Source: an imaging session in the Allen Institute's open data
# A picture that lasts for minutes: visual cortex in a mouse that sat still

This mouse was supposed to run. For 26 minutes its wheel was coupled to a pattern of vertical stripes, so that brief breaks in the coupling would reveal how cortex signals a failed prediction. Instead it sat, and the stripes stood almost still in front of it.

Visual neurons are known for responding to change and adapting to whatever stays, so one might expect cortex to lose interest. Primary visual cortex (V1) did not. Almost half its cells kept reporting where the stripes lay on the retina, for minutes on end, and together they were precise to about a degree and a half. The next area along, the lateromedial area (LM), discriminated moving patterns just as well but kept much less of this information. The standing pattern also changed what an interruption meant. A moment of blank screen excited largely different cells according to whether the stripes had been standing or moving, and a brief change in the standing pattern left V1 in a lull of about two seconds.

## The circuit and the experiment

V1 receives the retinal image through the thalamus, chiefly in layer 4, and passes it to higher areas. LM is one of its main targets and is often compared with the second visual area of primates. Many V1 neurons are "simple" cells, which care exactly where light and dark fall within their receptive fields. "Complex" cells respond to a pattern over a range of positions. Building such tolerance is thought to be a central job of the visual hierarchy.

The animal was a four-month-old male from the Allen Institute's OpenScope programme. It expressed the calcium indicator jGCaMP8s, concentrated in cell bodies, in excitatory and inhibitory neurons alike. Two-photon imaging followed 1,277 cells in V1 and 989 in LM, 9.5 times a second for 72 minutes. Each area was sampled at about 60, 200, 320 and 420 µm, roughly from the top of layer 2 to layer 5. Activity is given as percentage change in fluorescence.

The stripes repeated every 25° of visual angle. They were interrupted 140 times, for a third of a second each, by a halt, a grey blank, or a drifting grating rotated by 45° or 90°. Other blocks presented flashed gratings, a replay of continuously moving stripes, small patches to map receptive fields, and a movie shown twice. Responses began 50 to 100 ms after the recorded stimulus times.

During the coupled block the mouse moved forward faster than 1 cm/s for only 1.7% of the time. None of the 35 halts caught it running, so there was no visual flow to halt, and only 0.1% of cells passed as excited. The session therefore cannot test whether cortex compares movement with its visual consequences.

## V1 tracks the stripes on the retina

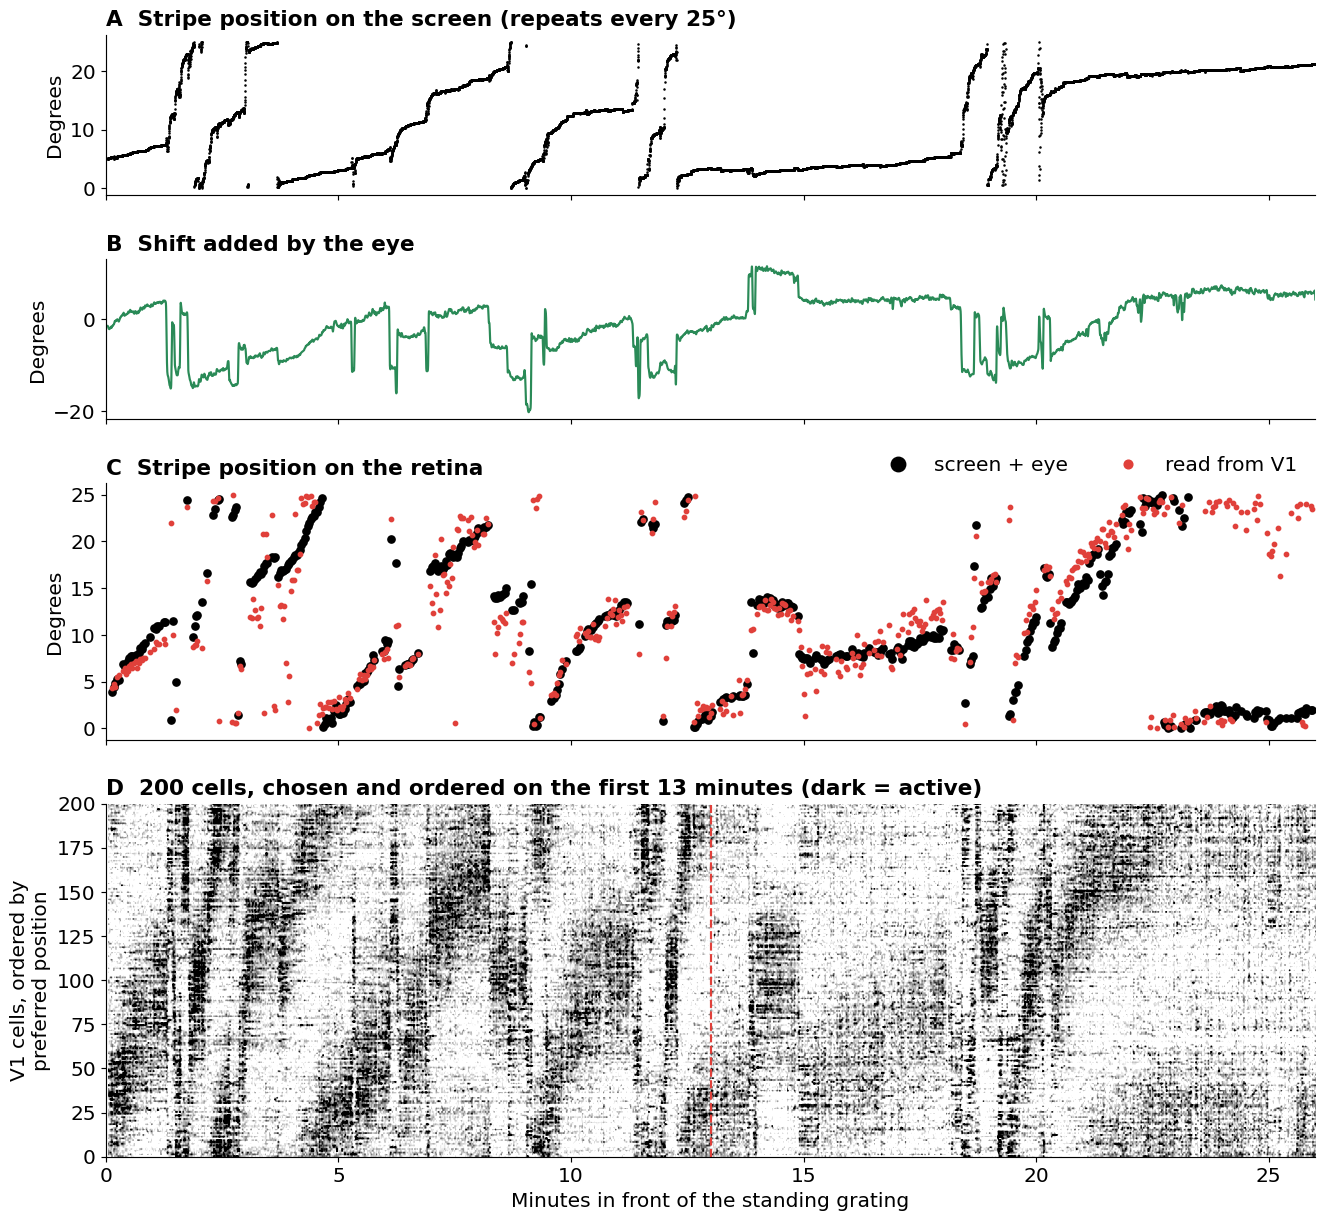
Two things moved the image. Fidgets on the wheel nudged the stripes across the screen (A). The eye made occasional jumps followed by long, slow drifts, mostly within a range of about 19° (B). Their sum is the position of the stripes on the retina (C). In the quiet periods this crept along at only about a tenth of a degree per second.

V1 cells divided the possible positions among themselves. As the image crept, one group fell quiet and another took over, and when the eye jumped the active group changed with it (D). Retinal position predicted the activity of 586 V1 cells, or 46%, in stretches of time not used to measure their preference. About 1% would pass by chance. Position on the screen alone worked for only 6% of cells, and eye position alone for 7%. V1 was thus describing the retinal image, with little sign of correcting for where the eye pointed.

Most cells were individually noisy: position explained a median 11% of a selective cell's otherwise unexplained variance. Together they were precise. Two seconds of V1 activity located the stripes with a median error of 1.4°, where random guessing gives 6.25°. Thirty random cells achieved 2.3°, and a hundred achieved 1.7°.

The cell counts already discount pupil size, slow drift in the recording and signals common to a whole imaging plane. Discounting the glow of the tissue around each cell as well left 45% selective. The conversion of eye movement into degrees had to be estimated from the neurons themselves, but a conversion taken from one half of the block worked equally well in the other.

Selectivity rose with depth, from 23% of cells near the surface to 42%, 51% and 57% in the deeper planes, much as tuning for drifting gratings did. It formed no detectable map. Cells 15 to 30 µm apart had preferences about as unrelated as those of cells hundreds of micrometres apart. Only touching cells agreed, and their light may simply have mixed.

The likely mechanism is the simple-cell receptive field, with a bright or dark stripe resting on the appropriate subregion. Yet orientation mattered less than that account suggests. Position selectivity appeared in 65% of cells that preferred vertical drifting stripes, but also in 49% of those that preferred horizontal ones. My guess is that much of the sustained drive reports local lightness or darkness, inherited from ON and OFF thalamic inputs. Many mouse V1 cells are known to respond to just one of the two polarities (Tring, Duan and Ringach, 2022), although that study found them clustered, and no clustering was evident here.

## The signal lasts for minutes

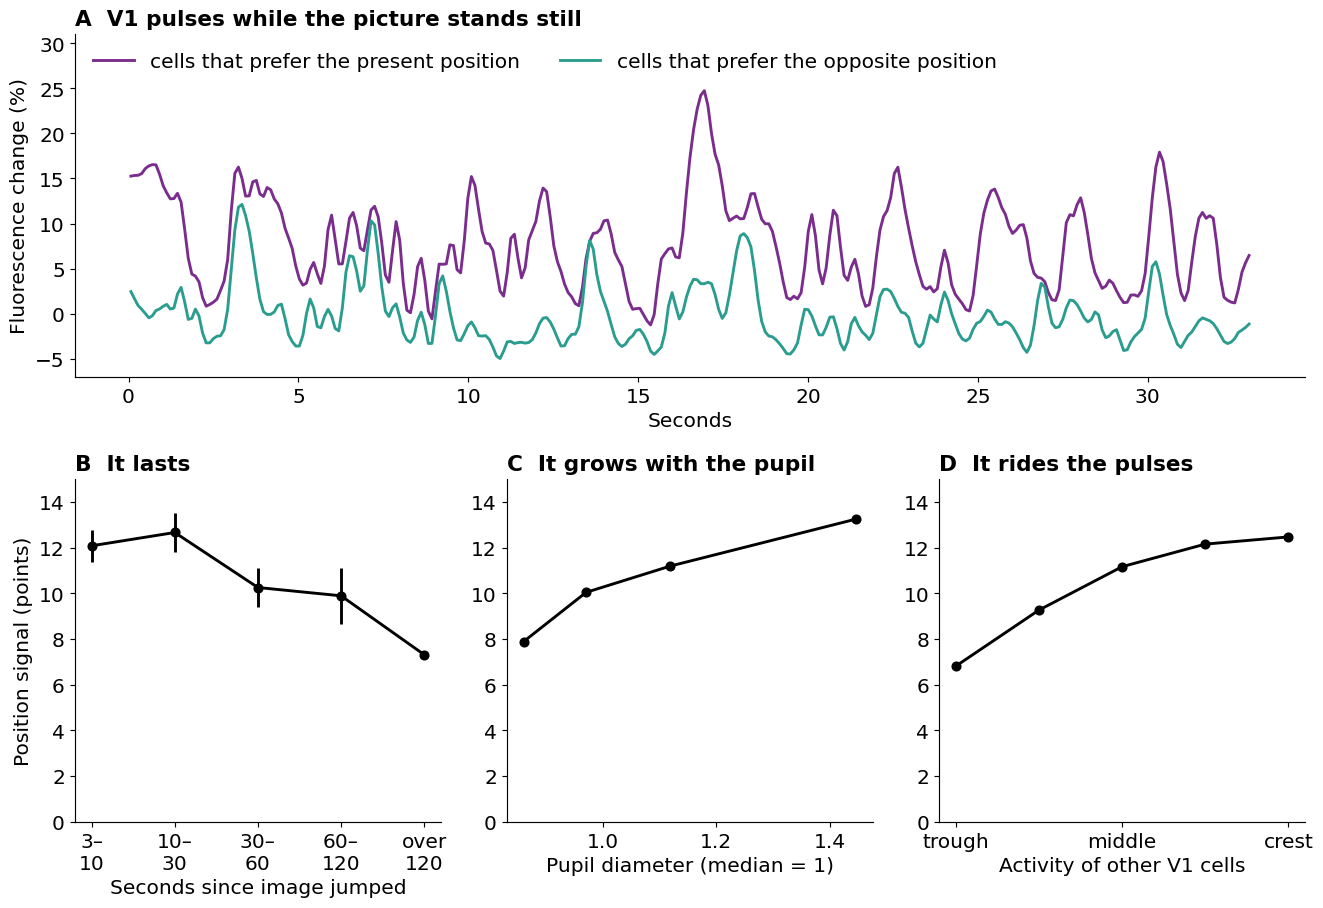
Cells that preferred the present stripe position averaged 11.2% above their baseline fluorescence. Cells that preferred the opposite position, half a cycle away, averaged 0.8%. The gap between the two groups, about ten percentage points, is called the position signal here. It had the correct sign in 99% of the two-second samples.

The signal was 12.1 points in the period 3 to 10 seconds after the retinal image last jumped, and 9.9 points after one to two minutes (B). Beyond two minutes, reached in only two pauses, it was still 7.3. Not all of this decline need be adaptation. Within the longest pauses, the signal after the first minute was about 85% of that in the first 15 seconds, a drop too small to establish from so few pauses. Nor did it need the interruptions to refresh it: more than 30 seconds after the last visible one, it stood at 9.1 points.

Its strength was also tied to the animal's state. It rose from 7.9 points when the pupil was smallest to 13.3 when it was largest (C), and it weakened as the block wore on. Pupil size and elapsed time accounted for about two-thirds of the decline after a jump. A wider pupil admits more light as well as indicating arousal, so either could contribute.

In people, an image held fixed on the retina fades within seconds. The image here was never fixed. It crept by 1° to 14° during the long pauses, handing the signal on to fresh cells, although about seven points remained when it had stayed within 3° for over a minute. Tremor too small for the eye camera may have kept it alive, and sustained retinal and thalamic channels could also supply a steady drive. Whichever applies, V1 needed no frequent saccades to keep its picture.

## A steady picture is carried by unsteady activity

V1 did not hold this pattern at a constant level. Its population activity swelled and collapsed in irregular pulses, the larger ones coming about 15 times a minute, typically 3.6 seconds apart (A, above). Such pulses occurred throughout the session but were strongest in front of the standing stripes, especially when the pupil was small. At matched pupil size these slow fluctuations had a standard deviation of 2.1% there, against 1.7% with moving stripes, 1.4 to 1.7% with flashed gratings and 1.3% with the movie. The pulses were nearly unrelated to wheel or eye movement, with correlations of about 0.06 or less.

They spanned the imaged depths: average activity at 205 and 428 µm correlated at 0.79. They also spanned the imaged field. The slow fluctuations of pairs of V1 cells correlated at 0.10 when 20 to 50 µm apart, and still at 0.08 when more than 300 µm apart. LM shared the pulses only in part, and pairs drawn from the two areas correlated at 0.03.

The pulses lifted the cells that matched the stimulus about twice as much as those that did not. The position signal therefore grew from 6.8 points in the troughs to 12.5 on the crests (D), with troughs and crests judged from a separate set of cells. Slow, shared fluctuations are a familiar feature of quiet wakefulness. Here they behaved partly as a gain on the visual input. A plausible mechanism is that each wave of network excitation brings many cells near threshold, and the steady input from the stripes decides which of them fire.

## LM keeps the pattern and loses much of its position

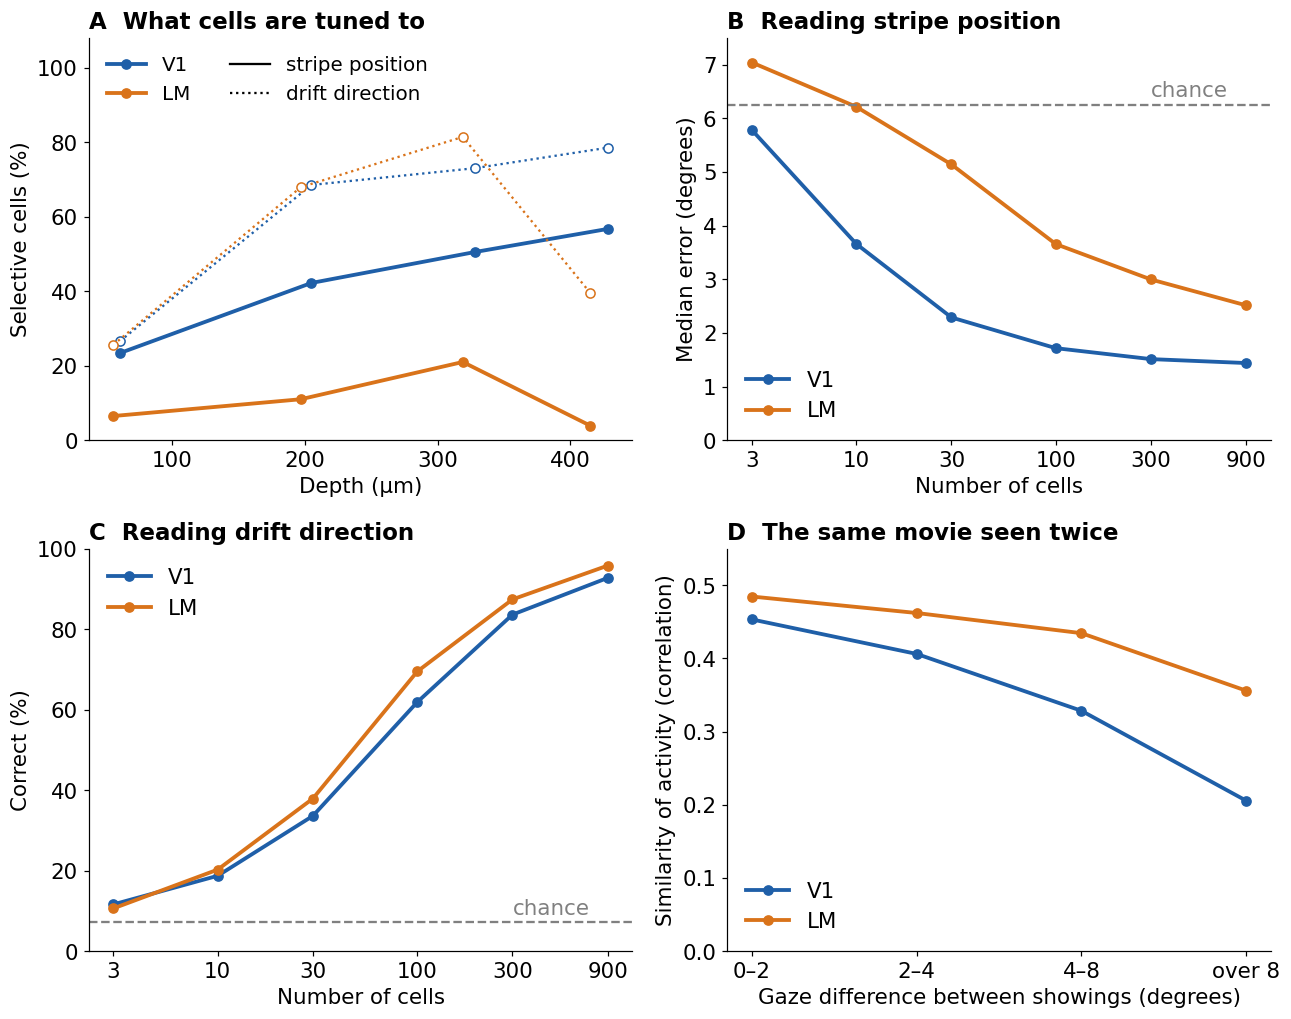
Only 11% of LM cells followed stripe position, against 46% in V1, and LM fell short at every depth (A). The contrast was starker among strongly selective cells, those for which position explained more than a fifth of the remaining variance. V1 had 127 of them and LM had one. All 989 LM cells together located the stripes to 2.5°, no better than 30 cells from V1 (B).

Except in its deepest plane, LM was not simply less responsive or less well imaged. Near 200 µm, about 68% of cells in each area distinguished among drifting gratings, yet 42% in V1 and 11% in LM followed position. A hundred LM cells identified which of 14 drift directions had been flashed on 70% of trials, compared with 62% for a hundred V1 cells and 7% by chance. Either whole population reached about 95% (C).

The movie gave an independent test, because the eye often pointed in different directions at the same moment of the two showings (D). When gaze agreed to within 2°, reliably driven cells repeated their activity pattern about equally well in the two areas, with correlations of 0.45 in V1 and 0.49 in LM. When gaze differed by more than 8°, V1 dropped to 0.21, while LM held at 0.36. Each degree of gaze difference cost V1 about twice as much as LM, even allowing for pupil size.

This is what would happen if LM cells pooled V1 inputs that prefer similar patterns at different positions, or simply had coarser receptive fields. Tolerance to such changes is known to grow along the lateral visual areas of the rat (Tafazoli and colleagues, 2017). Here it was evident after one step, under the animal's own eye movements. Two qualifications apply. The imaged parts of V1 and LM looked at locations about 28° apart. LM might also adapt more completely to a stationary image, although that would not explain the movie result.

## A blank excites different cells after standing and moving stripes

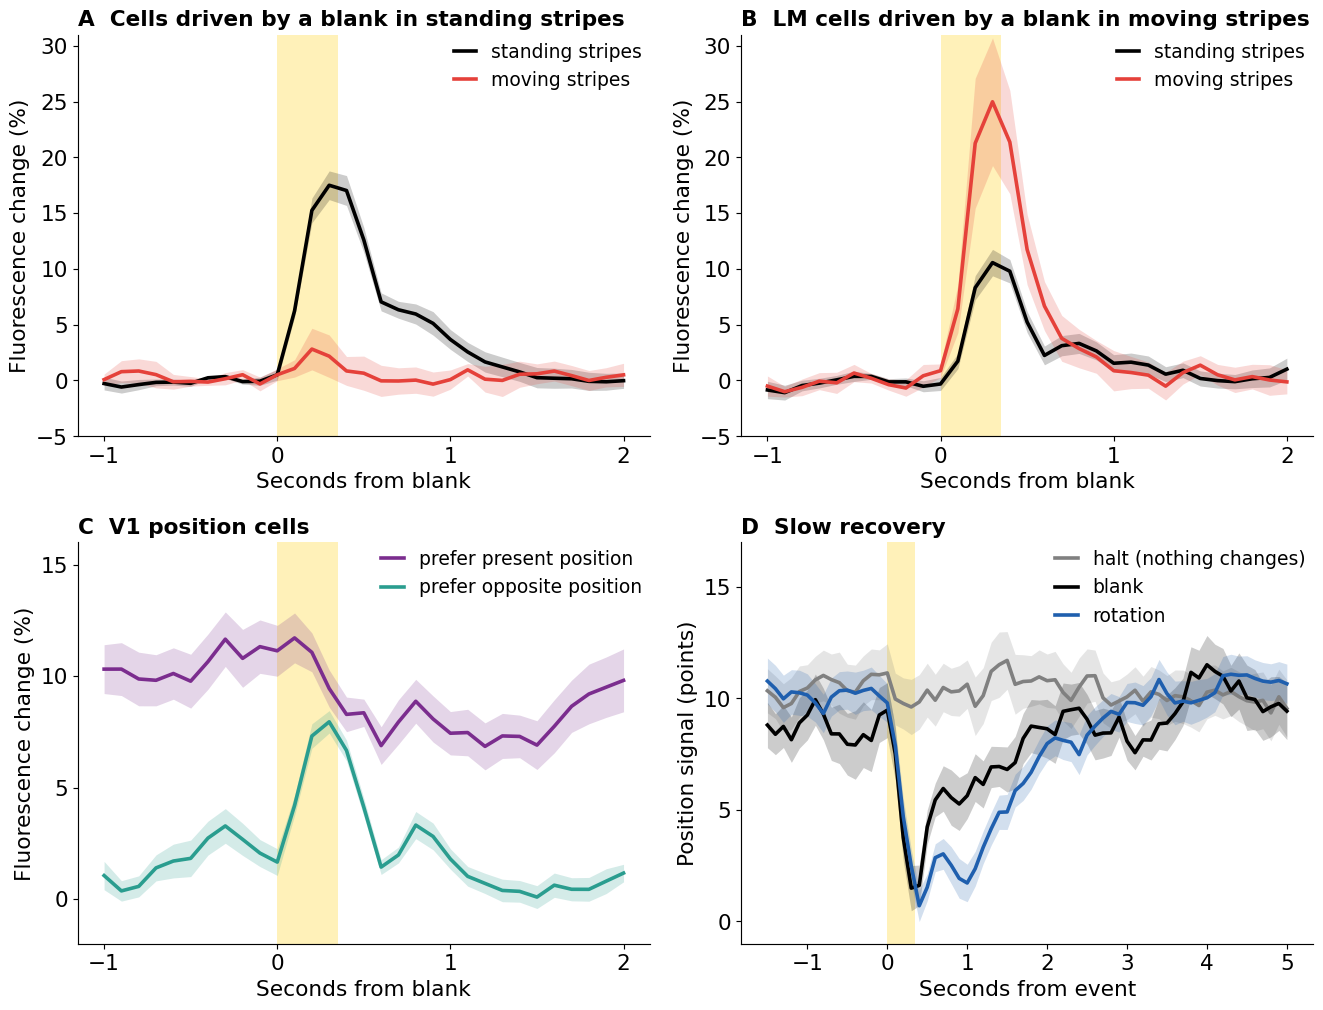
The rotated gratings each excited about 15% of all cells, largely those that ordinary tuning would predict. Across cells, the responses correlated at 0.80 and 0.72 with responses to the same gratings flashed in a separate block.

Replacing the standing stripes with grey excited 13% of cells, almost as many as a new grating did. Blank-driven cells, picked on half the trials, rose by about 17% on the other half. When the same blank interrupted moving stripes, eight times later in the session, they rose by only 1 to 2% (A). But other cells answered instead, chiefly in LM. Its most responsive twentieth rose by 18% on trials not used to pick them, against 8% when the stripes had been standing (B). The equivalent V1 cells rose by only 4%. Across all cells, responses to the blank in the two settings correlated at just 0.12, whereas responses to a rotation correlated at 0.61. Blanks were rare and unannounced in both settings, so rarity alone cannot explain which cells responded.

In V1, the position of the vanished stripes also mattered. Cells that were quiet at the present stripe position rose by 4.7 points during the blank, whereas the cells already active barely changed (C). The quiet group gained more on 31 of 35 trials, which brought the two groups to about the same estimated firing. Rotations lifted the quiet cells in the same way. Blank-driven cells were about equally common in the two areas, but the activity depended on the preceding stripe position in 32% of them in V1 and only 5% in LM.

One guess at the cause is local adaptation followed by rebound. To a patch of retina that has lain under a dark stripe, grey is a brightening, and to its neighbour under a light stripe it is a darkening. Moving stripes leave no such imprint. This account predicts a negative afterimage, yet the position signal fell to nearly zero without reversing. Of 84 V1 cells selective for position both before and during the blank, only five switched to the opposite position, or about a third if their preceding activity is subtracted. Lingering calcium could hide a brief reversal, or the transient and sustained responses may draw on different inputs.

A response to a missing stimulus is easily read as a prediction error, and this session cannot exclude one. But a blank is itself a visual change and may need no prediction, much as responses to halted visual flow can arise from ordinary feature tuning (Muzzu and Saleem, 2021). Indeed, halts of the replayed stripes, which the sitting mouse did not control, raised the most responsive twentieth of LM cells by 21%.

## A third of a second of change costs V1 about two seconds

When the stripes came back, V1 did not pick up where it had left off. One to two seconds after a blank or rotation began, its estimated firing was 29% below the preceding level: about 35% after rotations and, less reliably, about 20% after blanks. LM fell by 12%. Fluorescence was reliably lowered in 42% of V1 cells and 22% of LM cells, and raised in about 1% overall.

The position signal recovered slowly (D, above). After a rotation it fell from about ten points to two at the one-second mark, and regained its former size about three seconds after the event began. Recovery after a blank was quicker. Halts, which changed nothing on the screen, produced no lull.

Fatigue of the cells that had just fired cannot be the whole explanation, because cells that a rotation did not excite were suppressed too. Startle is also unlikely: the pupil typically did not change, and the lull was at least as deep on trials without dilation. When the same events interrupted moving stripes, LM dipped just as much. V1 showed no detectable lull then, but its firing was already about as low as in the lull. What it briefly lost may thus be the extra activity that a standing image sustains.

My guess is that the burst recruits slow inhibition in cortex or thalamus and forces the network into one of its own troughs. The recovery time resembles the spacing of the spontaneous pulses, which would fit a shared mechanism. It also suggests that the sustained picture depends on network activity that takes time to rebuild.

## Arousal recruits the deep cells

The mouse appeared to grow drowsy in front of the stripes. Its pupil diameter shrank by a quarter between the first and last five minutes, then doubled within seconds when flashed gratings resumed and it began to move. Across the session, 100 random cells predicted 59% of the variance in pupil size, and 900 predicted 74%. The tissue between the cells predicted it too, so blood flow and movement may contribute.

Depth mattered more than area. While the mouse was still, estimated firing rose with the pupil in 49% of cells in the deepest planes, but in only 13% of those nearest the surface. In fluorescence the gap was smaller, 53% against 26%. Acetylcholine is a candidate cause, since it enhances responses in layer 5 of mouse visual cortex while leaving those of layer 2/3 unchanged (Yogesh and Keller, 2024). Arousal did little for the readout of flashed gratings, which improved from 63% to 67% correct between small and large pupils for 100 cells.

Some of the shallowest cells appeared to be suppressed by arousal, but the surrounding tissue also dimmed, by about 1.5% at the widest pupils. Allowing for this cut the suppressed fraction from 22% to 13%, with most of the remainder in V1. Dilating blood vessels are known to dim two-photon signals (Yogesh and colleagues, 2025) and may explain part of the apparent suppression.

## What this one mouse shows

These results come from one animal, one patch of each area and one stripe pattern. Excitatory and inhibitory cells could not be told apart, layers are inferred from depth, and none of the proposed mechanisms was tested by intervention.

Within those limits, part of the slow wandering of V1 activity in a resting mouse had a visual cause, about a quarter of its variance from one half-minute to the next. It followed the creep of a nearly stationary scene across a drifting eye, scaled by arousal and by the network's own pulses. Without a record of eye position, that activity would have passed for spontaneous.

